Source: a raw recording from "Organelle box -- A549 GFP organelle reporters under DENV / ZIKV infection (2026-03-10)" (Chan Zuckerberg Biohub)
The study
Live human lung adenocarcinoma cells (A549), each well carrying one GFP-tagged organelle marker, were imaged in 3D every 6 h on a spinning-disk confocal, in two uninfected wells, one dengue well and one Zika well per marker.

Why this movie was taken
It is one of 16 dengue fields (well C2) with this marker; the collection allows comparison with Zika (16 fields, D2) and uninfected fields (31, A2 and B2). It was not chosen for what it shows. Two grey panels show one field. Left: GFP-H2BC21, marking chromatin, as a maximum projection that may not span the cells' whole depth; gamma 0.7, fixed contrast, brightest parts can saturate. Right: label-free phase, one plane, reconstructed from brightfield. Scale 0.353 µm per pixel. Only 4 frames, at 0, 6, 12 and 18 h after the first; filming began a few hours after virus was added, exact delay and dose not given. No channel reports which cells are infected. Cells can move, divide or detach unseen between frames. Bleaching, drift and focus are uncorrected; fields of one well may overlap and are not independent replicates.

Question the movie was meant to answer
Do the number, shape, position and chromatin appearance of nuclei, and the look of the cells in phase, change over 18 h in a dengue-exposed well, and would any change differ from uninfected fields?

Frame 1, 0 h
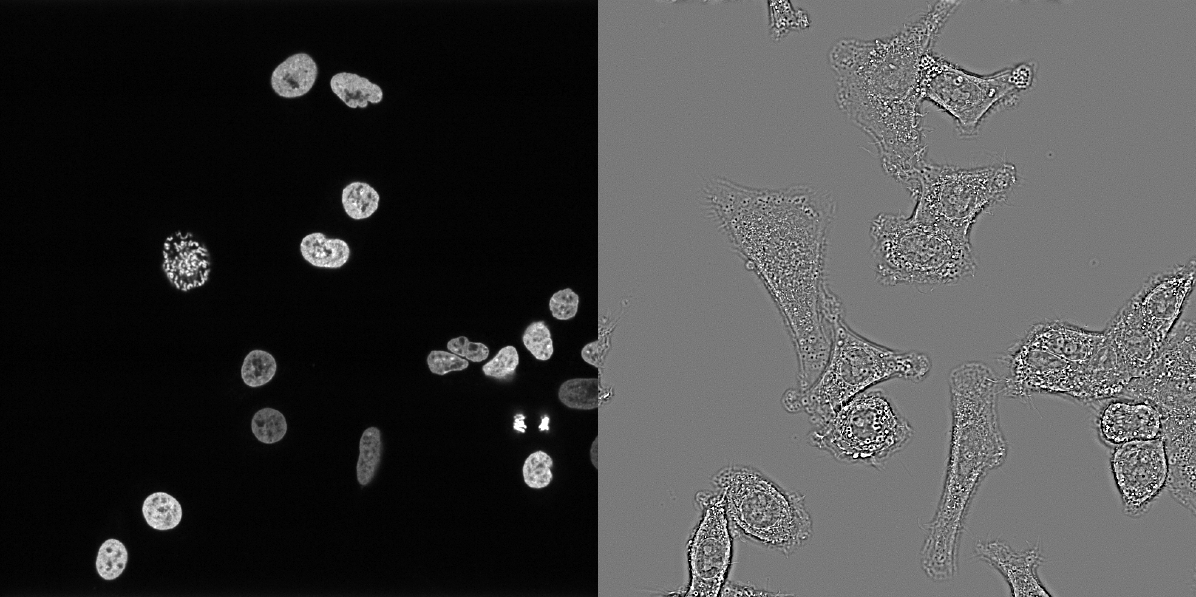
These are A549 lung carcinoma cells, an epithelial-derived line that spreads, crawls and divides on the dish. GFP-H2BC21 is a core histone packaged into nucleosomes, so its signal reports where DNA lies and how tightly it is packed: reticulated in interphase, excluded from nucleoli, intense in mitotic chromosomes. Dengue copies its RNA on ER membranes in the cytoplasm, but in other work its capsid and NS5 proteins also enter nuclei, and capsid binds core histones. The experiment asks whether exposure changes division, survival or chromatin organisation, though nothing here identifies infected cells.

At this point the population is sparse, attached and proliferating. About twenty nuclei are visible, most of them smooth interphase ovals with dark nucleolar holes. One compact cell is in anaphase, its two dense chromosome sets already separated. A broad, flat cell holds a large nucleus whose chromatin has condensed into discrete clumps, probably late prophase, although abnormal condensation cannot be excluded from one frame. A few nuclei are lobed or indented, which is common in aneuploid cancer lines and no sign of infection by itself. H2B levels vary between cells, probably through differing expression or DNA content. Cells show spread lamellae and no obvious widespread death, giving a baseline for later frames.

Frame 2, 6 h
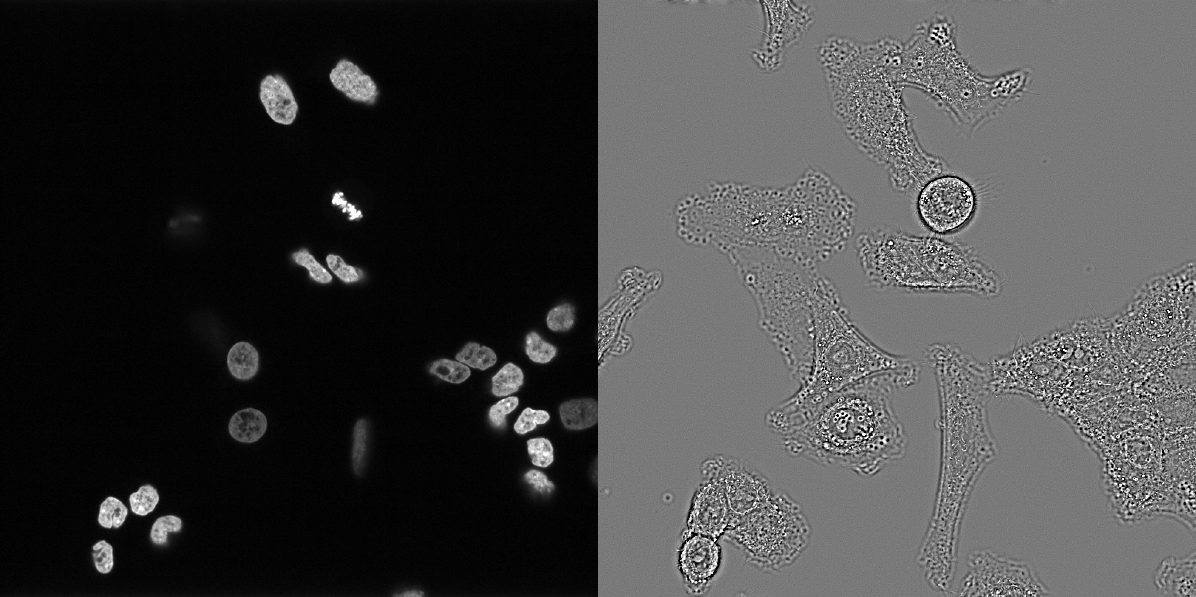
The population is still cycling, and about six cells have probably completed mitosis since 0 h. The condensed nucleus in the broad, flat cell is gone. Two spread cells now lie there, each with a faint, blurred H2B patch, which supports the late-prophase reading. The patches are probably daughter nuclei lying mostly outside the captured depth, rather than cells that lost chromatin.

The anaphase sets have probably become two of the small, clustered interphase nuclei nearby. The compact cell that touched the anaphase cell has probably divided too: its single large nucleus is gone, and the two cells together have given way to four small, crumpled nuclei in flattened cells. The isolated pair has become four small nuclei, one in a cell that is still rounded, as after a recent division. The bilobed nucleus has been replaced by two slim ones with a cell border between them in phase, so they are probably daughters rather than one binucleate cell. Its neighbour has rounded up, with retraction fibres, and aligned its chromosomes in a metaphase plate, seen edge-on.

About 26 nuclei are now visible, with a median area of about 130 µm² against 175 µm² at 0 h, as expected when many are new daughters. None is clearly fragmented or pyknotic. Exposure has therefore not visibly blocked division across the field, though infected cells could be few or at an early stage.

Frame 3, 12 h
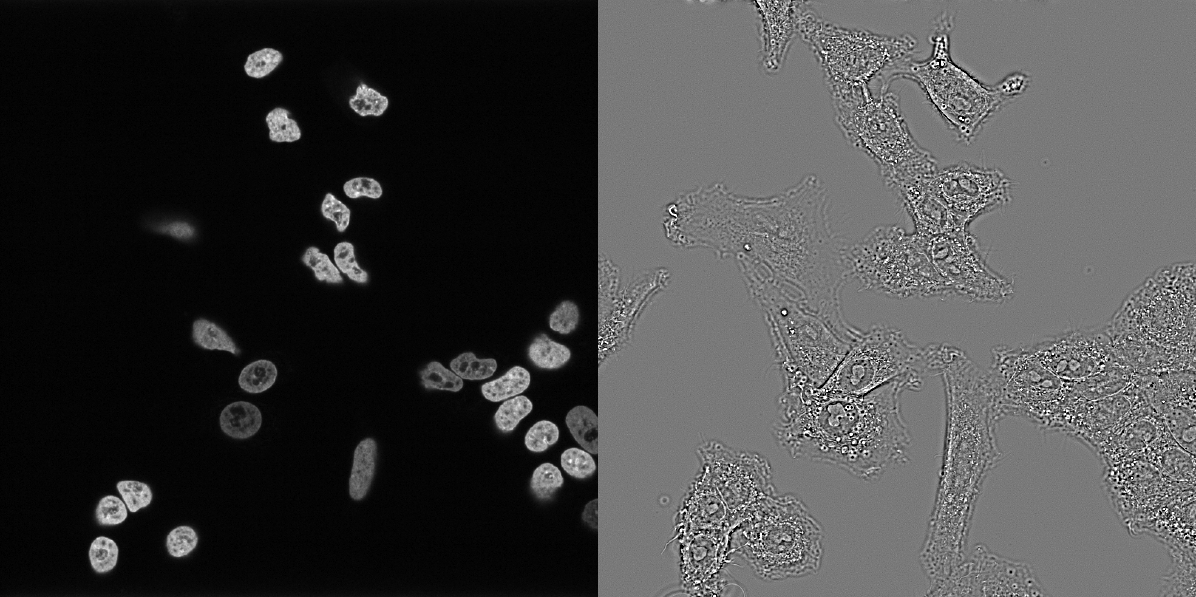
The cells have mostly returned to interphase, and at least one more has probably divided. The metaphase cell has completed mitosis: its plate is replaced by two smaller nuclei with nucleolar holes, and the rounded body by flattened, adherent cells. Above it, one large nucleus has apparently become two smaller ones in adjoining cells. Among the clustered cells, the four small, crumpled nuclei are now smoother and average about 150 µm² instead of 130 µm², as expected when daughters decondense chromatin and grow in G1.

One of the two faint H2B patches is now a recognisable, tapered nucleus, which supports the reading that it lay outside the captured depth.

The uppermost right cell has again retracted its lamella onto narrow processes, a shape it also had at 0 h, so it alternates between spreading and contraction. Its nucleus is smaller, indented and carries about 40% less H2B signal than at 6 h, with a faint out-of-focus haze beside it. It may be a new daughter whose sister lies outside the captured depth; contraction or early stress could also shrink it, but would less readily explain the lost signal. The cell with conspicuous round perinuclear vesicles has spread flat since 0 h and keeps them; they are not specific to infection.

About 27 nuclei are visible, none pyknotic. The absence of mitotic figures in one sparse snapshot does not show arrest.

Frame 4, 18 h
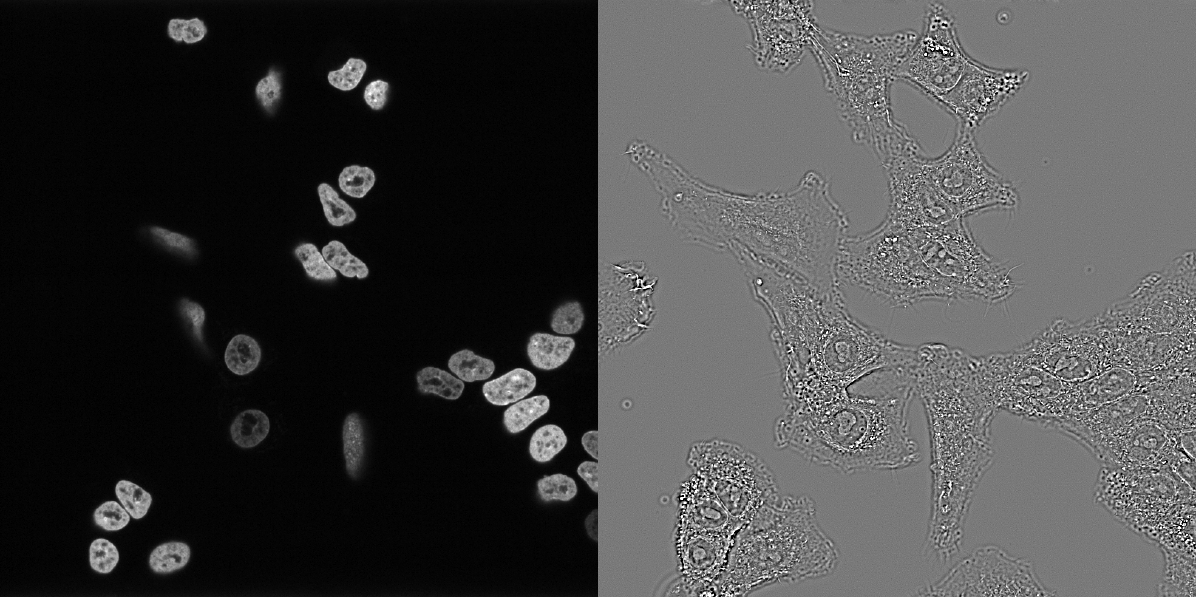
The population stays attached and in interphase, with cells growing and rearranging rather than dying. The retracted upper-right cell has apparently been replaced by two adjoining, better-spread cells with unequal nuclei, separated by a curved border. Division is likely because they occupy much the same footprint and keep the same processes, and it may already have happened by 12 h, when the one sharp nucleus carried a daughter-sized H2B signal. A neighbour could instead have crawled in. At the upper border, a nucleus has come into view in a cell still tethered to its neighbour by thin strands; it moved there by migration, so not every gained nucleus is a division.

In the central chain, the angular or bean-shaped nuclei are about 10 to 30% larger and smoother, with broader nucleolar holes. This fits continued post-mitotic growth, nucleolar fusion and changing tension as the cells respread. The flat cell has lost most of its large perinuclear vesicles while its nucleus and nucleoli stay in focus, so that state was reversible. The tapered nucleus is blurred again, probably because it shifted partly outside the captured depth.

About 28 nuclei are visible, against roughly 20 at the start, although migration contributes to the count. None is pyknotic or fragmented, and no consistent chromatin change emerges. Few infected cells, early infection or mild effects all remain possible; only uninfected fields can show whether growth was slowed.

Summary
A549 cells proliferate by condensing and segregating their chromosomes, then decondensing chromatin as daughters respread. H2B follows that cycle; phase shows the cell body. At 0 h about twenty nuclei were present, with one cell in anaphase and a broad, flat cell probably in late prophase. By 6 h about six cells had probably divided: the flat cell had become two spread cells with faint nuclei, the anaphase cell and its compact neighbour had given four small nuclei, the isolated pair had given four more, the bilobed nucleus had become two, and another cell had rounded into metaphase. By 12 h that plate had given way to two interphase nuclei in flattened cells, and a cell above had probably divided. Between 6 and 18 h the contracting upper-right cell probably divided too, while many daughter nuclei grew and smoothed. About 28 nuclei were then visible, none pyknotic or fragmented. Dengue replicates on ER membranes in the cytoplasm (PMC6508626), and in other work its capsid binds core histones (PMC3164731) and its NS5 is found in nuclei of infected A549 cells at 24 h (PMC5021334), but no such effect was recognisable here.

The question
Partly. Visible nuclei increased from about 20 to 28 (0 to 18 h), mainly through division and mostly before 6 h, although migration and captured depth affect the count. Chromatin condensation at 0 and 6 h looks mitotic. Median nuclear area fell from about 175 to 130 µm² as daughters formed, then recovered to about 165 µm² by 18 h as crumpled nuclei smoothed; positions shifted as cells crawled and respread. Phase shows reversible rounding, retraction and vesicles, without death. Four uninfected fields look much the same: their nuclei increase roughly 1.4 to 1.8 fold against 1.4 fold here and in a second dengue field, and nuclear area, outline and texture at 18 h lie in the same range. Two uninfected fields contain dying cells, so the absence of death here is not distinctive. No clear difference is therefore seen, but a modest slowing of growth cannot be excluded from so few, differently crowded fields, and nothing shows which cells were infected. An unchanged look is compatible with few infected cells, early infection or mild effects.

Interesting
1. The two dim, round central nuclei do not divide over 18 h, and their mean H2B signal falls by about 35 and 50%. A dim, undivided nucleus in an uninfected field fades similarly, so the virus need not be the cause. Slow-cycling cells may carry less tagged H2B and replace bleached protein slowly, or this may be clonal variation or focus. Confidence is low, with only a few cells. Track division against volume-integrated H2B and DNA dye, with EdU and a lower light dose, in uninfected wells too.

2. The flat cell's probable daughters have elongated nuclei at 12 and 18 h, one tapered even when fairly sharp at 12 h. Strong spreading may stretch and flatten nuclei toward the edge of the captured depth. The tapering is fairly clear, its cause uncertain, since another elongated nucleus blurs and sharpens with depth alone. Examine full z-stacks with lamin staining, and relax actomyosin with blebbistatin.

3. One cell holds conspicuous perinuclear vesicles from 0 to 12 h as it spreads, then loses most by 18 h. They could be macropinosomes, swollen endolysosomes or lipid droplets. The change is clear, though focus may contribute; uninfected cells also show such vesicles, so no viral link is implied. Image dextran, LysoTracker and lipid dyes frequently, then stain for dengue NS3 or dsRNA.

